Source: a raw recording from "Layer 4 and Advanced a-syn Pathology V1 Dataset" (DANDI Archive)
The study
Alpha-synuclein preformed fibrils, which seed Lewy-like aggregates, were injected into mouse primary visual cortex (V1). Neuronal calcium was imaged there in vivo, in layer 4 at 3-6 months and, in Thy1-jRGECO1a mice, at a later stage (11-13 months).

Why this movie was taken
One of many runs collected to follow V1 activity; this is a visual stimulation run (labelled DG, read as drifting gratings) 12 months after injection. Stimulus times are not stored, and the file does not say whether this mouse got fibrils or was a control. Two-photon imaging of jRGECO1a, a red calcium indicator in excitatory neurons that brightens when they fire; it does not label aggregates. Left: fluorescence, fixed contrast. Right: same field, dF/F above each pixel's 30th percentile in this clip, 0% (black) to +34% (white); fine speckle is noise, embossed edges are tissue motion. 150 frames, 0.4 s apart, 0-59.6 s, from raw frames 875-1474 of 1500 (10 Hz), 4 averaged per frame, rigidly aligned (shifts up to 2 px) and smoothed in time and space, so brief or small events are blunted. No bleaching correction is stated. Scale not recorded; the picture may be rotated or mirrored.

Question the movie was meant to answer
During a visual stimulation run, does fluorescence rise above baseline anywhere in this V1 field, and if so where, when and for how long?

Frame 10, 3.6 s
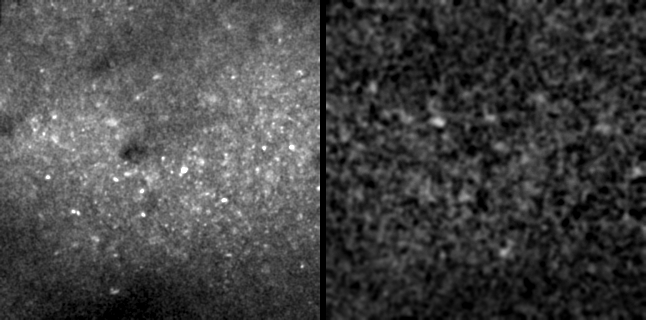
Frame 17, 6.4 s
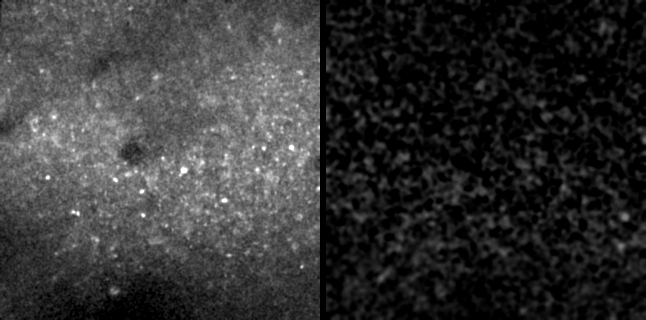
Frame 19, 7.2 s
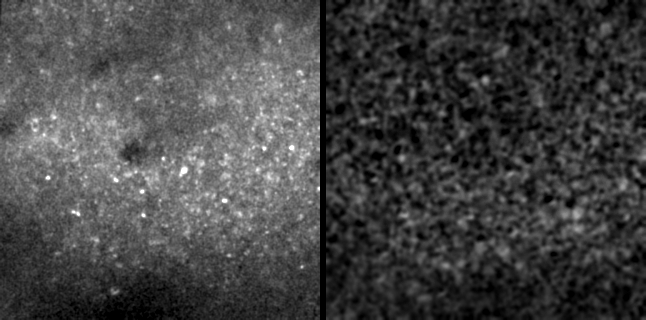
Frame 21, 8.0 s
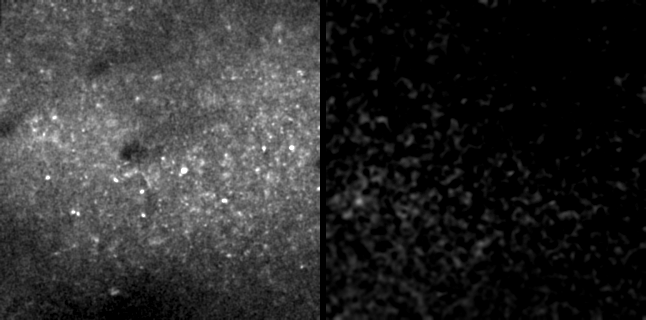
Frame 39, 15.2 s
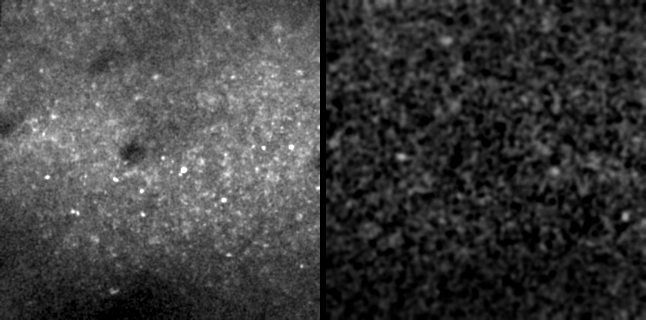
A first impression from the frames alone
The most active neuron returns once in every 12 s cycle, so 12 s rather than 4 s may be its main repeat. Seen: its bouts at 1.6, 13.6, 25.6, 37.2 and 49.6 s recur at nearly the same point of a 12 s cycle, in all five cycles of the clip. The second far-margin cell is active, strongly or weakly, in four of them (1.2, 25.6, 37.2, 49.6 s). The other clear bouts of the rounded body, 5.6 and 17.6 s, share a second slot 4 s later. The earlier notes stressed a 4 s beat with skips, but two fixed slots in a three-slot cycle is tighter. Known: V1 cells can prefer particular gratings. Inference: three 4 s presentations may repeat in fixed order, or a longer sequence may contain similar gratings 12 s apart. A fully shuffled order would not readily give five returns in a row. An intrinsic slow rhythm is less likely but not excluded.

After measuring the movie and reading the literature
Cell flashes on 4 s beat; 12 s unproven
One mouse visual-cortex cell brightened about every 12 seconds, five times out of five, but all seven of its clear flashes fit a much tighter 4-second beat, and one minute of recording without a stimulus log cannot show whether 12 seconds is a real repeat or a chance pattern.

The deciding tests could not be run: there is no stimulus log, no first 87.5 s of this recording, and no blank-screen run of this mouse. The verdict on the 12 s interpretation is therefore 'cannot tell'.

The cell and its timing are real. The rounded body brightens by 15-43% at 1.6, 5.6, 13.6, 17.6, 25.6, 37.2 and 49.6 s, without saturation or notable local movement, and random spots almost never do so. It returns in 5 of 5 12 s cycles. The 'second slot' is filled in only 2 of 5, and the partner cell also fires outside the proposed slot.

The best-supported period is 4 s. All 7 of 7 bouts fit a 3.999 s grid with 0.10 s scatter; a scan gives vector strength 0.987 at 4 s and 0.621 at 12 s. A 4 s population comb appears here and in 2 of 4 other grating runs, weakly in a third, and not in the single spontaneous run. Gratings every 4 s are the ordinary reading; that cause is inferred.

Does 12 s add anything? Before selection, yes: every-third slots average 19.6% against 5.2%, p 0.010. After scanning periods, p is 0.36. The field's every-third-slot similarity falls from p 0.013 to 0.145 without this body, and 0 of 5 other movies show it by that test. The main clip does have a near-threshold 24 s population period (corrected p 0.053), which a 12 s or 24 s order would allow.

One other grating run, mouse 1232, shows population responses returning 32 s later (corrected p 0.009), with smaller returns at 12 and 20 s. A longer sequence can thus create 12 s gaps. But the 32 s repeat survives scanning in only 1 of 4 other grating runs, is absent in this clip, and its suggested positions fit the body worse (p 0.118) than every-third slots. The clip's weak signals make that negative weak. I hold a longer sequence at about 50%, shuffled order with chance at 28%, a true 12 or 24 s order at 15%.

Frame averaging and smoothing blur events but cannot readily make a 4 s beat, as the identically processed spontaneous run lacks it. The 60 s excerpt could make 12 s look regular: it holds five such cycles and under two of 32 s.

The nearest opened paper, PMC6181368, already shows grating-tuned V1 neurons with this indicator. Nothing biological is left as new, fibril status is unknown, and interest is low.

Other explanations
1. Shuffled order plus chance and selection: about 28%. For: p 0.36 after scanning. Against: one grating run, of another mouse, has a repeating order; each session's order may differ.
2. A true fixed repeat of 12 s (or 24 s) in this run: about 15%. For: body p 0.010 and 0.030 before selection; main-clip population mod-3 z 2.0 and mod-6 z 2.6, the best period being 6 slots, scan-corrected p 0.053. Against: mod-3 p goes from 0.013 to 0.145 when the body is removed and 0.264 when both cells are; mod-3 in 0 of 5 other movies.
3. Intrinsic slow rhythm: about 5%. Against: 0.10 s scatter on a 4.00 s grid and the population comb. Not excluded, since no blank-screen run of this mouse was available.
4. Artefact: about 2%. Local shifts 0.1 px, no saturation, cell-sized. Averaging 4 raw frames and 1-2-1 smoothing blur events but have no 10-frame period; the spontaneous run, processed the same way, lacks the comb. The excerpt can, however, produce an apparent 12 s regularity: it holds five cycles. Global 5-10% dips exist; a local annulus was used.

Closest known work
Nearest opened: PMC6181368 (passages): Thy1-jRGECO1a V1 neurons, subsets tuned to gratings moving in eight directions. Same: indicator, area, stimulus type. Differs: no fibrils, anaesthetised, 29 Hz, no repeat-interval analysis in passages read. PMC6448874 (passages): eight directions, 3 s grating plus 5 s gray, random order per repetition; same kind of trial-locked response, shuffled order. PMC7092962 (passages): many V1 neurons respond robustly to gratings, 16 directions, long blanks. PMC8643497 (passages): cortical dysfunction after striatal fibril seeding; no grating passage returned. PMC8397766 (abstract only): grating responses stable across sessions. Left as new: no biology; only an inferred trial period for files lacking stimulus times.

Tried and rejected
My earlier wording that a 32 s repeat holds in 3 of 4 other grating runs is narrowed: mod-8 p 0.016 (1235) and 0.020 (rec_16238572) in a check become best-period p 0.151 and 0.104 after scanning. In rec_16238572 mod-4 and mod-5 score similarly (p 0.010, 0.020), lag-8 depends on ROI number (p 0.115, 0.022, 0.004), and removing the slots near a large field-wide brightening lowers mod-8 z from 2.2 to 1.3. rec_16238581 gave mod-5 p 0.008 in a check but nothing corrected (0.473), showing that such p values arise without a clear 4 s beat.
Power: scrambling cells in mouse 1232, mod-8 is detected in 100%, 88%, 75%, 33%, 17% of trials with 100, 50, 33, 25, 10% of cells left locked; slot SD is 0.86 in the main clip against 1.60. So the main-clip negative is weak.
The population power spectrum did not show 4 s in the main clip (0.13, null 95% 0.36); the time-by-time comb did. Its single-cell autocorrelation showed 12, 20, 24 and 32 s peaks in the main clip and 12, 20, 32 s in mouse 1232, without a slot-permutation test. Per-cell circular shift preserves each cell's repeats and was discarded. The template was also weakly positive in the spontaneous run (p 0.087). Response phases suggest recording-locked stimuli, but differ by movie and window; not claimed.

